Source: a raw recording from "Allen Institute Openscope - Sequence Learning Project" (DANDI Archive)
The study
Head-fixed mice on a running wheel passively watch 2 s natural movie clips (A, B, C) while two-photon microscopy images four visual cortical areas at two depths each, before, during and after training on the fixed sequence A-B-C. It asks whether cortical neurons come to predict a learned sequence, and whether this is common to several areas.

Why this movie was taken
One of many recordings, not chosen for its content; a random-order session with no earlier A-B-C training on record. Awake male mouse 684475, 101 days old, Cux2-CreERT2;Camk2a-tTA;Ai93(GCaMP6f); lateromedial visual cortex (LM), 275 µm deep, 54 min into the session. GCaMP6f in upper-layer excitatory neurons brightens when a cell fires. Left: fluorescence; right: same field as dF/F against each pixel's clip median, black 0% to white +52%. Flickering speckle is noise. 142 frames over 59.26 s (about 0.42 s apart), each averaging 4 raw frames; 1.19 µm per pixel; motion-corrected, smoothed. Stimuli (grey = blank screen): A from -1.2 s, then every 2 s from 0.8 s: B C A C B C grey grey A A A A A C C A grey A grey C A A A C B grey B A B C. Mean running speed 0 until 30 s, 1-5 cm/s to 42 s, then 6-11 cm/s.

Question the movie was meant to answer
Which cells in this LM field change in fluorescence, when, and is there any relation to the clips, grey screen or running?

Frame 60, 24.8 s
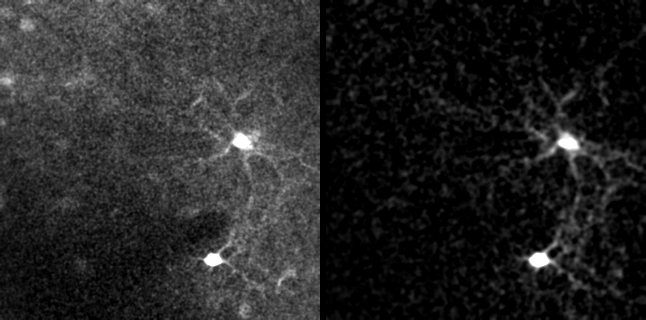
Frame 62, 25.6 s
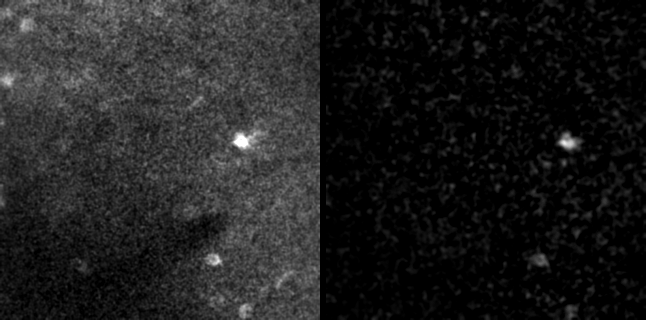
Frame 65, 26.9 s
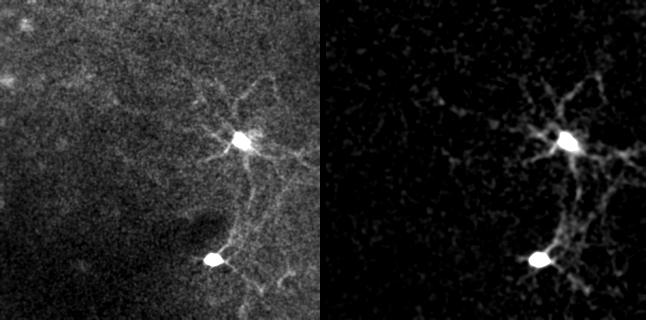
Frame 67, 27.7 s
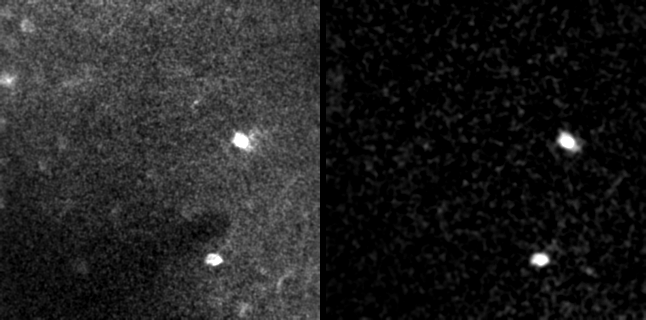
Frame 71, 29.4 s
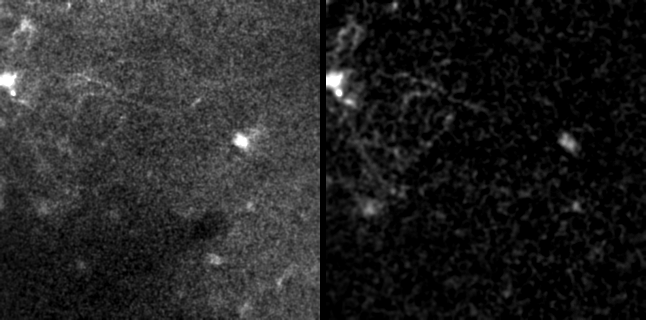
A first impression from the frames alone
One neuron's clearest rises fall within about 0.3 s after clip A ends, whatever follows and whether the mouse is still or running. The notes treat these rises separately. Together, the lower soma of the pair is raised at 24.8, 26.9, 32.8, 37.0 and 47.1 s, and A ends at 24.8, 26.8, 32.8, 36.8 and 46.8 s. What follows is A, C, grey, grey and C, so the next stimulus is not the common factor. The first two rises came with the mouse still and the rest during recorded running. A feature in the last frames of A, or an A-specific offset response, would fit. It missed most other A endings (for example 18.8, 20.8, 22.8, 42.8, 44.8 and 56.8 s) and rose moderately late in C at 30.3 s, so any response is unreliable. This cell was picked after looking at many cells.

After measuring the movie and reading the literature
One neuron fires, unreliably, as clip A ends
In a mouse watching short film clips in random order, five of one visual-cortex neuron's seven detectable brightenings came around the end of clip A, but eight of thirteen A endings gave none, and whether the cell saw the last picture or the change is unknown.

The tests that would decide this cannot be run here: the whole-session trace at full rate, and the same cell on another day. The field was recorded six days later, but this soma is not visible there. What follows rests on one cell and one minute.

Five of the neuron's seven detectable rises carry stamps 0.0 to 0.3 s after an A ending, 9 to 23 times the noise. The other two, smaller, are 1.5 s into C. Eight of 13 A endings gave nothing; none of 17 other endings gave a rise (p=0.009). "Still or running" is weaker than it sounds, as only one rise came with brisk running.

Could chance do it? Shifting event times gives p=0.002, and shifts inside the active period p=0.004-0.005. Without the two big bursts shared with the upper neighbour, 3 of 4 or 3 of 5 rises remain at A ends, p=0.016-0.018. Correcting for cells and clips searched gives 0.005 for clip ends alone, 0.03 for all phases, 0.06 for a stricter joint shift. I put real locking at about 70%.

Could processing do it? The soma brightens in place while dark corner and field median stay flat, and no frame repeats, so projection or motion is unlikely. Averaging four raw frames cannot create the rises, but blurs them over 0.42 s, and the stamp's meaning within that is unknown: the "after" could be "just before". Display clipping hides the two largest peaks. Excerpting is the real risk: one minute of a long session, with the cell picked from it.

Do other cells do this? After correction, two of five opened movies contain an end-locked cell: in V1 of this mouse, 6 of 7 rises at C ends; in PM of another mouse, 5 of 6 at B ends whether C, B or grey followed. The V1 training movie does not pass (p=0.115), and neither other LM movie shows one (p=0.99, 0.72). So the property is seen in three cells, one in LM, and I claim no wider group.

Seen: timing and failures. Untested: cause. A late picture feature, A's offset, and change away from A all fit. A-to-other boundaries gave 4 of 7 rises, A-to-A 1 of 6 (p=0.27). State dependence of the failures is inference.

No source paper was found. The nearest opened paper, PMC8397750, describes sparse, time-precise, variable movie episodes in mouse V1. What is left is a single LM example at a clip's end.

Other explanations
1. Late feature of A: about 40%. For: late-clip cells exist elsewhere (PM late-A cell, 5 of 5 detected rises 1.5-1.7 s into A; a neighbour in this LM field in training, 4 of 6 onsets 1.28-1.59 s into A). Against: should also follow A-to-A boundaries, where 1 of 6 gave a rise.
2. A's offset, or change away from A: about 25%. For: A to non-A gave 4 of 7 (4 of 4 in 24.8-46.8 s) against 1 of 6 for A to A. Against: p=0.27; the 4 of 4 window is post hoc; timing is not resolved.
3. Chance from a searched field: about 30%. For: corrected p 0.005 to 0.06 depending on the search counted; p=0.016-0.018 once the shared bursts are dropped; one minute. Against: checks.
4. Shared population event: under 10% as sole cause. For: bursts at 24.8 and 26.9 s shared with the upper cell, which itself scores p=0.007 for A ends; other cells active near 37.4 and 47.5 s. Against: the population rise after 38.8 s did not include this cell; at 32.8 s few others rose.
5. Motion, light leak, neuropil or repeated frames: under 3%.
Rivals 1-3 overlap with 4; figures are judgements.

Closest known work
Nearest: PMC8397750 (opened, passages read): mouse V1 layer 2/3 neurons respond to repeated natural-movie clips in sparse spiking episodes, precise in time but variable in rate across trials and weeks. Same: sparse, time-locked, unreliable. Differs: V1, fixed movie, no varied successor.
PMC10619982 (opened, passages read): most visual neurons fire in specific movie sub-segments, also in stationary data. Differs: electrophysiology, long movie, AM-PM and not LM, no clip-end analysis seen.
PMC12094227 (abstract only): responses to images and omission in a task. PMC10506534 (abstract only): saccade-responsive visual neurons, an untested nuisance since no eye data are in the movie.
Left as new: one LM cell whose rises gather at the end of a clip with varied successors.

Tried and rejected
Drift, repeated frames, light leak, whole-field change: rejected. Same cell in training: field registers 12-14 px leftward, soma not seen, one weak rise late in C. Field-wide A-end effect: of 12 other hand-picked cells only the burst partner scored, attributed to the shared bursts. V1 training cells with A-end rises: dropped, as that movie fails the corrected test (p=0.115), and A's end is always B's onset there. Not possible here: full-rate timing, whole-session trace, eye data.

